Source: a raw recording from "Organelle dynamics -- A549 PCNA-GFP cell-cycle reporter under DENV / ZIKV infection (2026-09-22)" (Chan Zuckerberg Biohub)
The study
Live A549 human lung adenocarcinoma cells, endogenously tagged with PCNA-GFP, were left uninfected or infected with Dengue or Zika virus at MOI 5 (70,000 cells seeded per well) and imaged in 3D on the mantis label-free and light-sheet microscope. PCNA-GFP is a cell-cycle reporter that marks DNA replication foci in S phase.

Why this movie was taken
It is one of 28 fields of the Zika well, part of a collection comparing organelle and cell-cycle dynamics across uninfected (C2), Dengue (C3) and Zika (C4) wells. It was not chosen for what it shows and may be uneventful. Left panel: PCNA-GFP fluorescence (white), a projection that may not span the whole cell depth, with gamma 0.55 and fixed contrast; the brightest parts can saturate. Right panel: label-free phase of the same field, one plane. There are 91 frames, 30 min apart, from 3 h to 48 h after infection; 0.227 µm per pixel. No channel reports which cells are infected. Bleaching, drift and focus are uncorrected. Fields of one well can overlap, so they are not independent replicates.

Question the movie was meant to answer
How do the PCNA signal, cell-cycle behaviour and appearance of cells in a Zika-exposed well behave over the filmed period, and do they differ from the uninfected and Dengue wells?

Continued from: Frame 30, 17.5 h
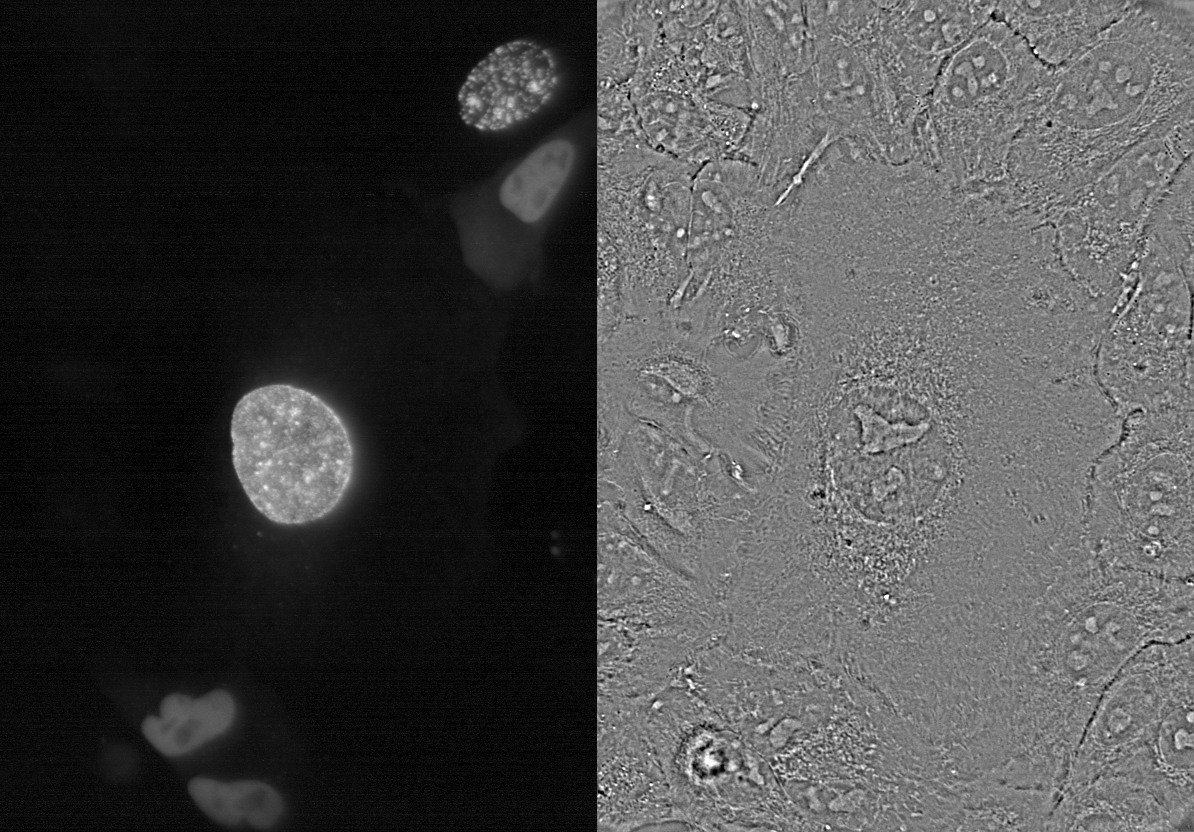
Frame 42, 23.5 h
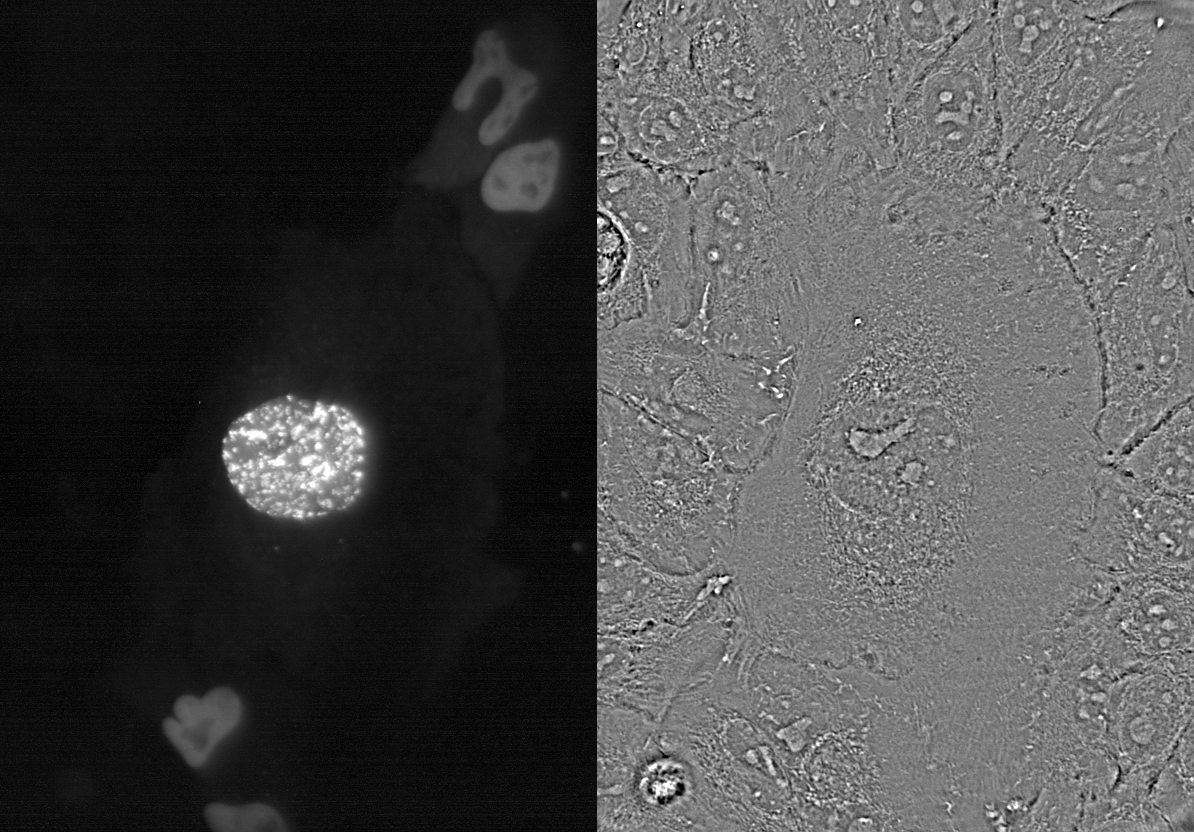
The upper replicating cell completes S phase and goes through mitosis. Its late foci dwindle to a few by 18.5 h and are gone by 19 h, so the clamps have unloaded after about 12 to 12.5 h of replication. The nucleus stays smooth, fitting G2, until 20.5 h; at 21 h the cell has rounded on retraction fibres with PCNA throughout and a chromosome-like bar inside, about 2 h after its last foci. By 21.5 h a ragged, respreading cell occupies that area, probably one daughter, because a second dim fluorescent body lies at the field edge. Nuclear PCNA recovers as import resumes, but the nucleus becomes horseshoe-shaped, perhaps because the envelope re-formed around an open ring of chromosomes.

The central cell is still replicating about 14 h after its first foci. From 21.5 h its rim and scattered spots give way to large, very bright clusters, with darker gaps between them by 23.5 h, as clamps concentrate on late-replicating heterochromatin. Slow replication or stress could contribute to this long S phase.

The sister nuclei and the 13.5 h daughter keep smooth PCNA, consistent with prolonged G1. PCNA-dim neighbours at both sides also round up. None of this identifies infection.

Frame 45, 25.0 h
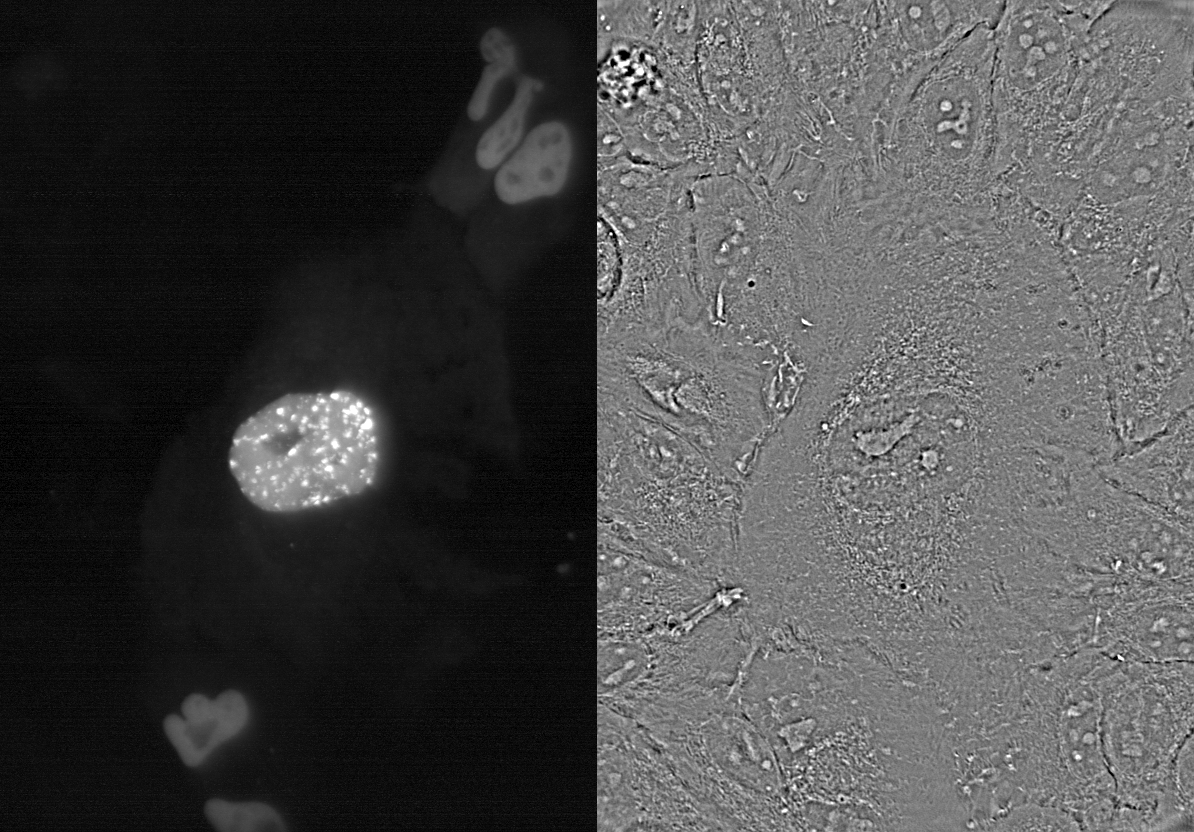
The central cell is nearing the end of S phase, about 15.5 h after its first foci. Its PCNA clusters, packed almost throughout the nucleus at 23.5 h, thin steadily into fewer, separate spots by 25 h, while the smooth signal between them becomes more evident and the dark shadow of its large nucleolus emerges. Clamps are probably unloading as late-replicating domains finish, returning PCNA to the nucleoplasm. Replication is therefore slow but not arrested.

In the respreading daughter, the bridge joining the arms of the horseshoe nucleus narrows until they look nearly separate. Thin chromatin-containing envelope may still join them, or the link may lie outside the projection. The adjacent nucleus and the lobed sister nucleus keep smooth PCNA, with no sign of S-phase entry.

A PCNA-negative, heavily vesiculated body appears among the left-hand neighbours from 24 h and persists, suggesting a dying cell or its debris. This alone does not implicate Zika, since infection is unmarked.

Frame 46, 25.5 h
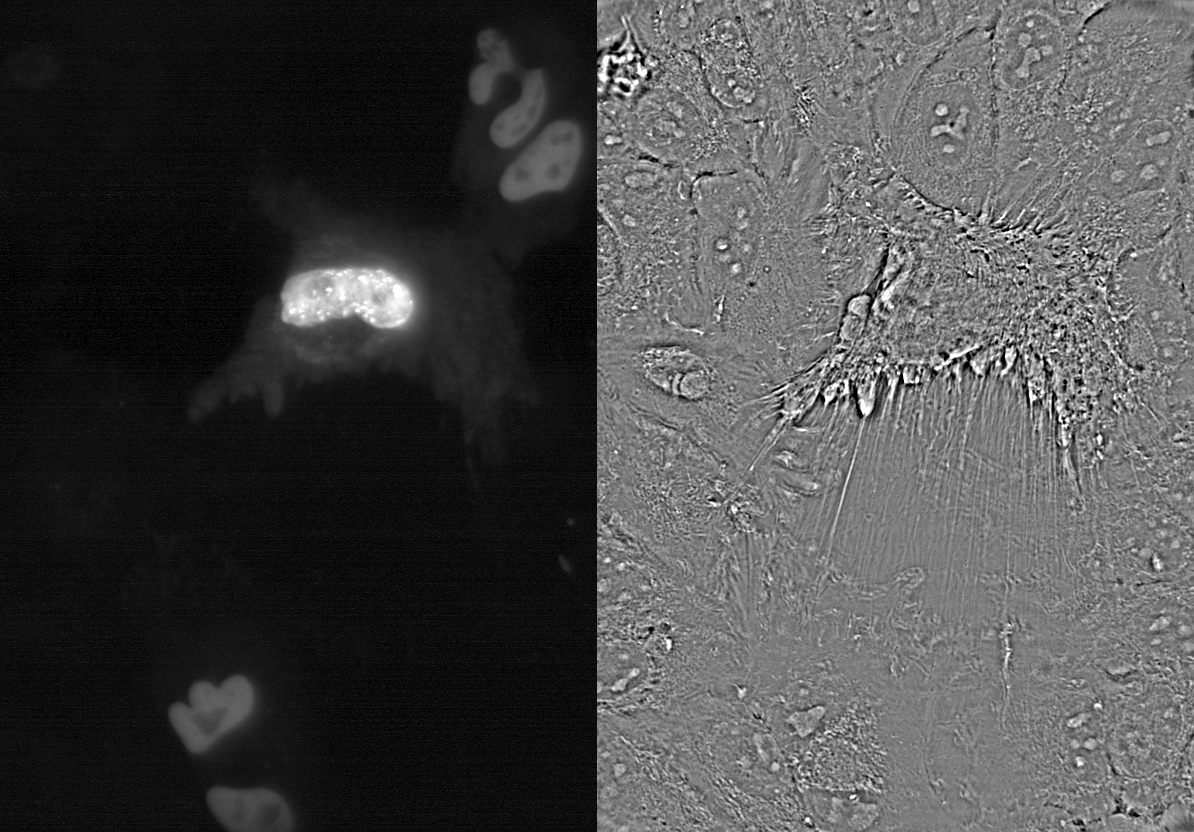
The central cell abruptly loses its spread shape while still in S phase. Within half an hour its broad rear lamella collapses toward the nucleus, leaving a blebbed, scalloped edge and long parallel retraction fibres across the ground it covered. The nucleus shifts about 35 µm the same way while its neighbours barely move, so this is not stage drift. Probably its rear adhesions gave way under actomyosin tension, as in a sudden tail release, although stress or the start of death could also cause it.

The nucleus folds into a bean shape with roughly half its former projected area, probably because the contracting cell no longer flattens it. PCNA stays sharply nuclear and focal, so the envelope is intact and this is not mitotic rounding. Its brighter diffuse signal may reflect greater thickness as much as clamp unloading.

The horseshoe nucleus's arms again look joined, weakening my earlier suggestion that they were separating.

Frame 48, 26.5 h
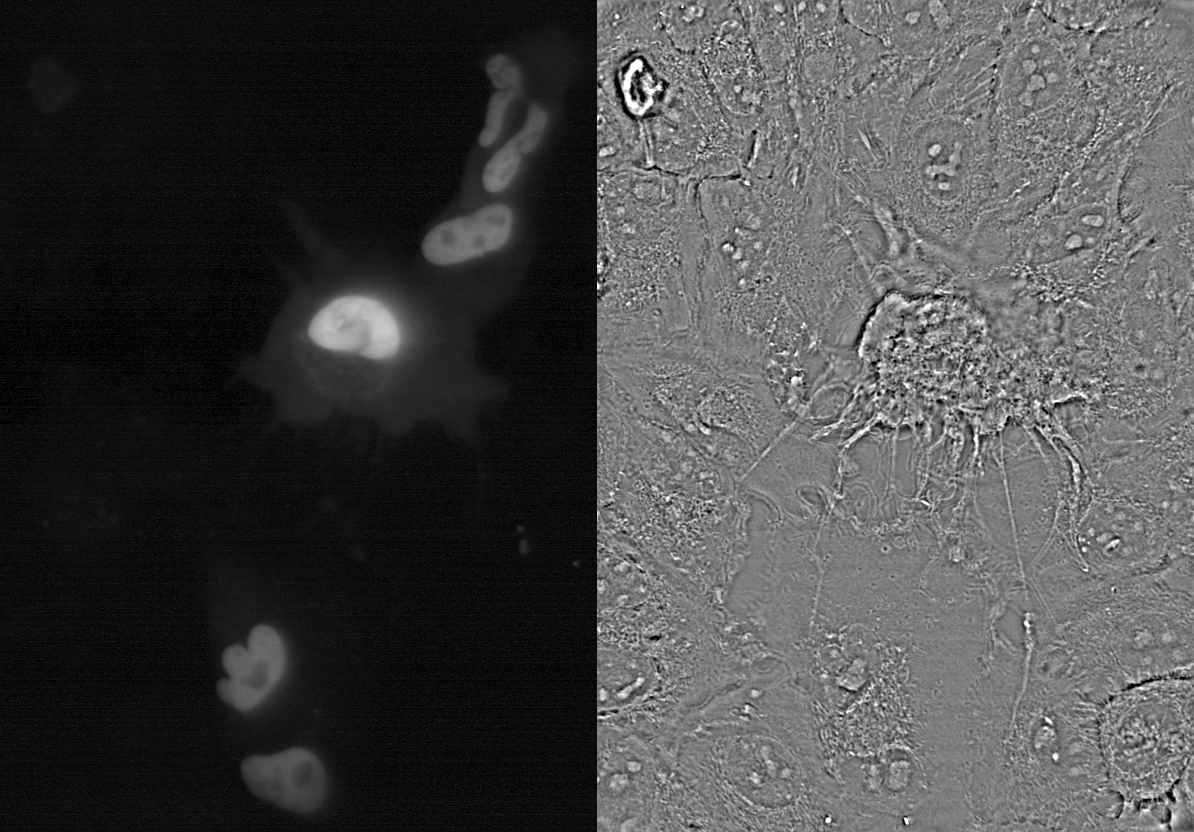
The central cell appears to finish S phase as its contraction continues. Its many bright PCNA foci at 25.5 h are gone by 26 h and the nucleus stays smooth through 26.5 h, consistent with clamps unloading into G2 about 16.5 h after the first foci. The loss is abrupt, so stress-induced unloading is possible, and thickness or near-saturation could hide weak foci. PCNA remains confined to the nucleus, now compact and folded, so the envelope looks intact and this is neither mitosis nor clear death. The cell body draws into a thicker, granular mass, and its dense retraction fibres thin to a few strands as remaining attachments release or break.

Neighbours shift around it. The smooth nucleus beside the horseshoe moves about 23 µm toward the central cell, and the horseshoe's arms stretch, their connection still unresolved. The sister nuclei move about 12–13 µm toward the vacated ground. A PCNA-negative cell at the lower right rounds up with condensed, chromosome-like clumps inside, so it is entering mitosis. The vesiculated body compacts, consistent with dying debris.

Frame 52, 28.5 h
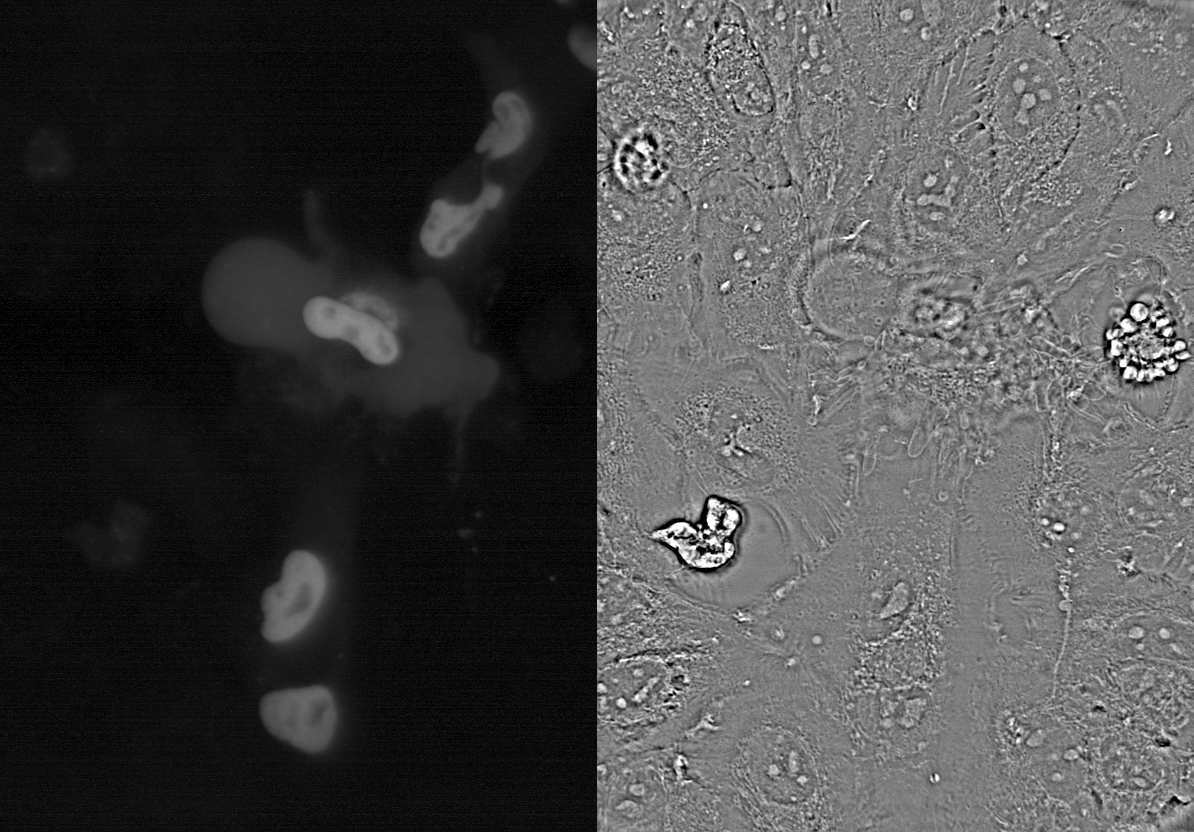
The central cell is probably dying by swelling and losing nuclear containment. Until 27.5 h its contracted nucleus keeps bright PCNA; by 28 h only a dim crescent remains, the cytoplasm is brighter, and a large smooth balloon of plasma membrane has formed. The nuclear envelope has evidently become leaky. The balloon still holds PCNA, so the membrane has not fully ruptured, while fading organelle contrast fits necrotic swelling. Mitotic envelope breakdown is less likely, as no rounded cell or chromosome plate appears. Its earlier contraction and abrupt loss of foci may therefore have been stress before death, not completed S phase.

The bright nucleus now lying there belongs to the smooth-PCNA neighbour, which has migrated about 33 µm since 26.5 h to overlap the dying cell. The horseshoe's arms now look like two nuclei joined by a thin strand. The sister nuclei advance, PCNA still smooth.

Division continues alongside death: the rounded cell at the lower right shows a chromosome plate at 27 h and has flattened into two cells by 28.5 h. Two grape-like blebbing bodies appear, left at 27.5 h and right at 28.5 h; the left one shrinks into lumps, suggesting apoptosis. Clustered death could reflect Zika, but infection is unmarked.

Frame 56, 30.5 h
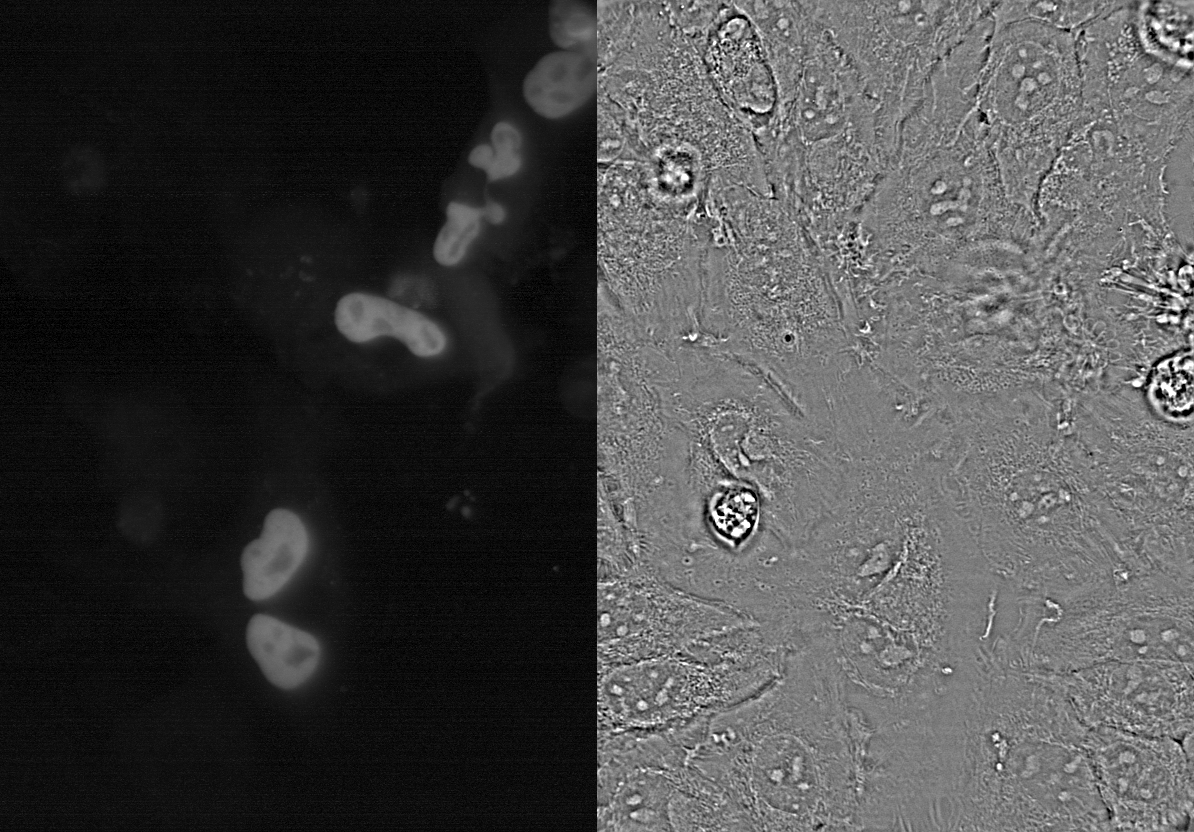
The central cell loses its plasma-membrane barrier, completing a necrosis-like death. Its balloon, still holding PCNA-GFP at 28.5 h, loses its phase outline by 29 h and dims stepwise until barely visible at 30.5 h. Neighbouring nuclei stay bright, so bleaching cannot explain this. The gradual loss over about two hours suggests leakage rather than a single burst. A faint nuclear remnant persists, perhaps PCNA trapped on chromatin. The overlapping neighbour appears alive, its elongated nucleus smooth with clear nucleoli.

The sister nuclei draw together: the trailing one advances about 16 µm and its partner about 11 µm, nearly closing the gap. Organelles that lay between them now lie largely alongside, further supporting one binucleate cell. Their smooth PCNA shows no S-phase entry.

The horseshoe's arms become more lobed and budded, still linked by a thin PCNA-containing strand. Both blebbing bodies compact and round up, consistent with late apoptosis, and a spiky cell retracts near the right-hand one. The growing number of deaths could reflect Zika, crowding or light stress.

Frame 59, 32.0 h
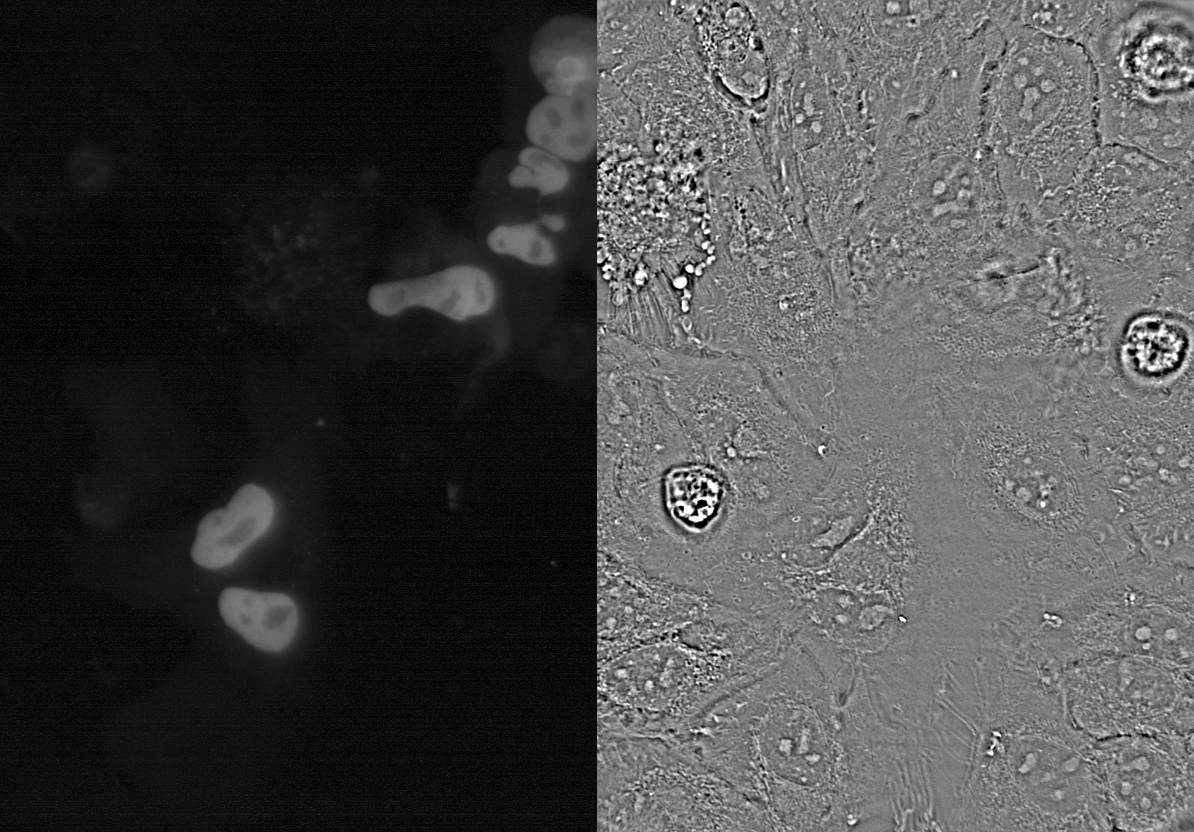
Another cell, at the left border, begins a sudden stress or death response. Still flat at 31.5 h, within half an hour it has contracted into a thick granular mass fringed with round blebs and retraction fibres. Rapid actomyosin contraction fits early apoptosis, but the dim PCNA in its area is not fragmented, so recovery is possible. Zika cannot be assigned as the cause.

The horseshoe nucleus's arms stay joined: the thin PCNA-containing strand runs from the upper arm to a small bud beside the lower one, and faint cytoplasm surrounds both. A nuclear or chromatin bridge left by abnormal mitosis is likely. The elongated neighbour migrates about 14 µm toward this cell, its nucleus becoming club-shaped, probably as cytoskeletal forces reshape it.

Faint PCNA-channel puncta multiply across a neighbouring granular cytoplasm, perhaps debris uptake or autofluorescent lysosomes; they are not replication foci. The dead cell's nuclear remnant fades further, while the sister nuclei migrate 9–11 µm with smooth PCNA.

